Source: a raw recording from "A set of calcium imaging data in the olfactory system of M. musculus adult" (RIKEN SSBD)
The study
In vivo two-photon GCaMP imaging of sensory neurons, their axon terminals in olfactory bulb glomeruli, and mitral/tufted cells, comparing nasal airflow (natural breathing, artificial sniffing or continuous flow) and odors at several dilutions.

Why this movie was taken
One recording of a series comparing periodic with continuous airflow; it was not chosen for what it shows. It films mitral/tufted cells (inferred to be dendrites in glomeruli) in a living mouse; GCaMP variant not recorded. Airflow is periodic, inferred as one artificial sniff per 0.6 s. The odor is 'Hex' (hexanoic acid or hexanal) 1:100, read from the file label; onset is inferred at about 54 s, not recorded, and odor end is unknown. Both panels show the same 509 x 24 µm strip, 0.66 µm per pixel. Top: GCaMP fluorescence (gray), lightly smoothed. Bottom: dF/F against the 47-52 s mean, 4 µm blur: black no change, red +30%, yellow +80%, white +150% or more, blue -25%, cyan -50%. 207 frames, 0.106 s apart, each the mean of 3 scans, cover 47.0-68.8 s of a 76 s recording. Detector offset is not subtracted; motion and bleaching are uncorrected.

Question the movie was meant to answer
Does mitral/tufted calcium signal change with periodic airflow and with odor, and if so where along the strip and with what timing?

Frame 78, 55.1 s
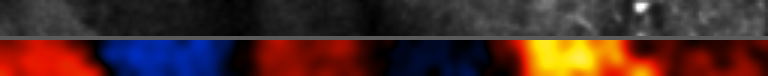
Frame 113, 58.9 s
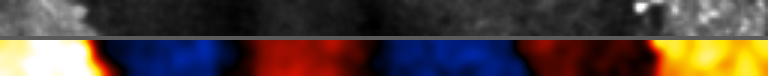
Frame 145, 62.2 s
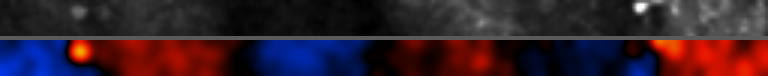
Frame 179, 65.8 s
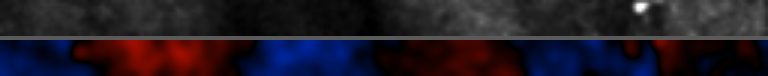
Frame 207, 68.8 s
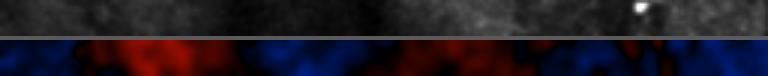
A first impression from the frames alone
After odor, the map becomes a persistent partial negative of the odor map. At 58.9 s the left end and left-of-middle are high and the two intervening domains low. At 62.2, 65.8, 68.2 and 68.8 s this is reversed. The domain beside the left end still reaches about +13% at 68.8 s, against +15% at 62.2 s, so its enhancement hardly decays over more than 6 s, while the odor-driven domains stay at or just below their means. This resembles a sensory afterimage, perhaps from fatigued receptors plus released inhibition. Caution: the reversal appears late in each sniff and resembles an exaggerated pre-odor late phase (53.8-54.4 s); it is absent at 66.3 s. Slow drift or bleaching could also contribute.

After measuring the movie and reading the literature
After a smell, half the mapped spots reverse
In all three recordings of one strip of a mouse's smell centre, three of six spots reversed after the smell ended (two excited ones fell below their usual level and one suppressed one rose above it) and stayed shifted for about eight seconds, an effect that a recent paper already describes.

Limits first. The map as a whole does not become its negative: three of six domains invert. There is no no-odor trial, no test odor and no second animal, so specificity and mechanism are untested.

What is seen. The strip contains six domains that behave as separate glomeruli (identity inferred). During odor L0, D2 and D4 are driven, D1 and D3 suppressed, and R gains a large sniff-locked swing. When the response ends at about 60.4 s, L0 falls to -18% at its lowest, D2 to about -9% and D1 rises to about +7% on cycle averages. These three have the sign opposite to their odor response in 12 of 12 cycles in each of three trials, nearly always beyond every pre-odor cycle. Matching sniff phase leaves their sign unchanged, and the apparent absence at 66.3 s was not real.

What goes against it. D3 exceeds its pre-odor range in 2 of 36 cycles, D4 is inconsistent, and R stays raised in 36 of 36. With R included the map correlation weakens to about -0.3, and to slightly positive in continuous airflow. Pre-odor cycles can also be anticorrelated with the odor map, to -0.76 in Hex_19. D1's enhancement does decay.

Could processing make it? Three-scan averaging gives 5.7 frames per sniff, so cycle means are adequately sampled. The 4 um blur can mix only domain borders, and cores were measured. Baseline subtraction fixes zero at 47-52 s but cannot create a step at odor end; omitting the detector offset shrinks dF/F without changing sign. The excerpt stops at 68.8 s and hides the final recovery. The strip is one plane, so axial motion is not excluded.

Explanation. A selective neural aftereffect is most likely. Receptor fatigue could lower L0 and D2, whose sniff-locked swing also shrinks, but does not readily lift D1. Released inhibition rests on one domain, and D3 argues against a general rule. Residual odor could explain R and perhaps D1.

Literature. The source paper could not be located. PMC13066794, opened, already reports anticorrelated, persistent inverted OFF patterns in mouse mitral/tufted glomeruli, calls them afterimages and leaves the mechanism open. This movie is a small independent example.

What is left as new. The same three domains invert with and without sniff pulses, and in two of two periodic trials the response to odor-free sniffs shrinks in L0 and D2 and grows in D1. The latter is weak: few blocks, uncorrected tests, possible indicator nonlinearity. The finding is real in part, and already known in kind.

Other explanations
1. Bleaching or slow drift, under 3%. Against: abrupt opposite changes in neighbours; pre-odor block differences at most 1.9% in L0, D1, D2 of the main movie (3.2% for D2 in Hex_17).
2. Lateral motion, under 2%: about 0.45 px, predicting at most 0.4%. Axial shift, about 5%: not testable, as the bright spot is saturated; it would have to recur in all three trials.
3. Exaggerated late sniff phase, under 5%. Against: phase-matched differences; present in continuous airflow.
4. Receptor fatigue lowering tonic or airflow drive to L0 and D2, about 40% as contributor. For: their sniff-locked amplitude falls. Does not readily explain D1's rise.
5. Residual odor: about 30% for R and the small cell at the L0 border (+16% falling to +2%); about 20% for D1, if low concentration excites it. Not excluded.
6. Blood-volume or optical change, about 5%, not tested.
7. Baseline offset by a previous trial: affects absolute level, not the step across the odor; untestable.
8. Processing, under 3%: see the full report.

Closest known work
NEAREST, PMC13066794 (opened in parts; iScience 2026). SAME: two-photon GCaMP6f imaging of mitral/tufted dendrites in mouse glomeruli, 5 s odors; ON and OFF patterns anticorrelated, ON responders suppressed and suppressed ones activated after odor; odor information lasting 10-15 s after single 1 s presentations and the whole 55 s interval after repeats; called an inverted afterimage. DIFFERS: hundreds of glomeruli; in the parts read, no artificial sniff versus continuous flow comparison and no sniff-amplitude analysis. LEFT AS NEW: only that the same three domains invert with and without sniff pulses, and the possible sniff-amplitude change.
PMC5719977 (opened by keyword): mitral cells adapt to continuous odor; no inverted map in the passages read.
PMC11908152 (opened by keyword): excitation and suppression across mitral/tufted glomeruli with concentration, relevant to rival 5; no offset result in the passages read.
PMC4585128 (abstract only): habituation after 30 s odor attributed to reduced peripheral input; relevant to rival 4.
PMC6397952 (abstract only): mitral/tufted responses to concentration decrements.
PMC3578271 (abstract only): offset-coding juxtaglomerular neurons.

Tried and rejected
Whole-map inversion: rejected, 3 of 6 domains. Correlation alone as proof: rejected, since pre-odor cycles in Hex_19 reach -0.76; replaced by per-domain counts and projection. Lateral shift: too small. Sniff-phase sampling: rejected for L0, D1, D2. Bleaching: pre-odor slopes and block differences do not match. Focus test with the bright spot: uninformative, saturated. Gray panel exaggerates dF/F relative to the colour panel, probably through black-level display scaling (inference), so colour values were used. The recording's last seconds are not in the movie, so full decay was not followed.

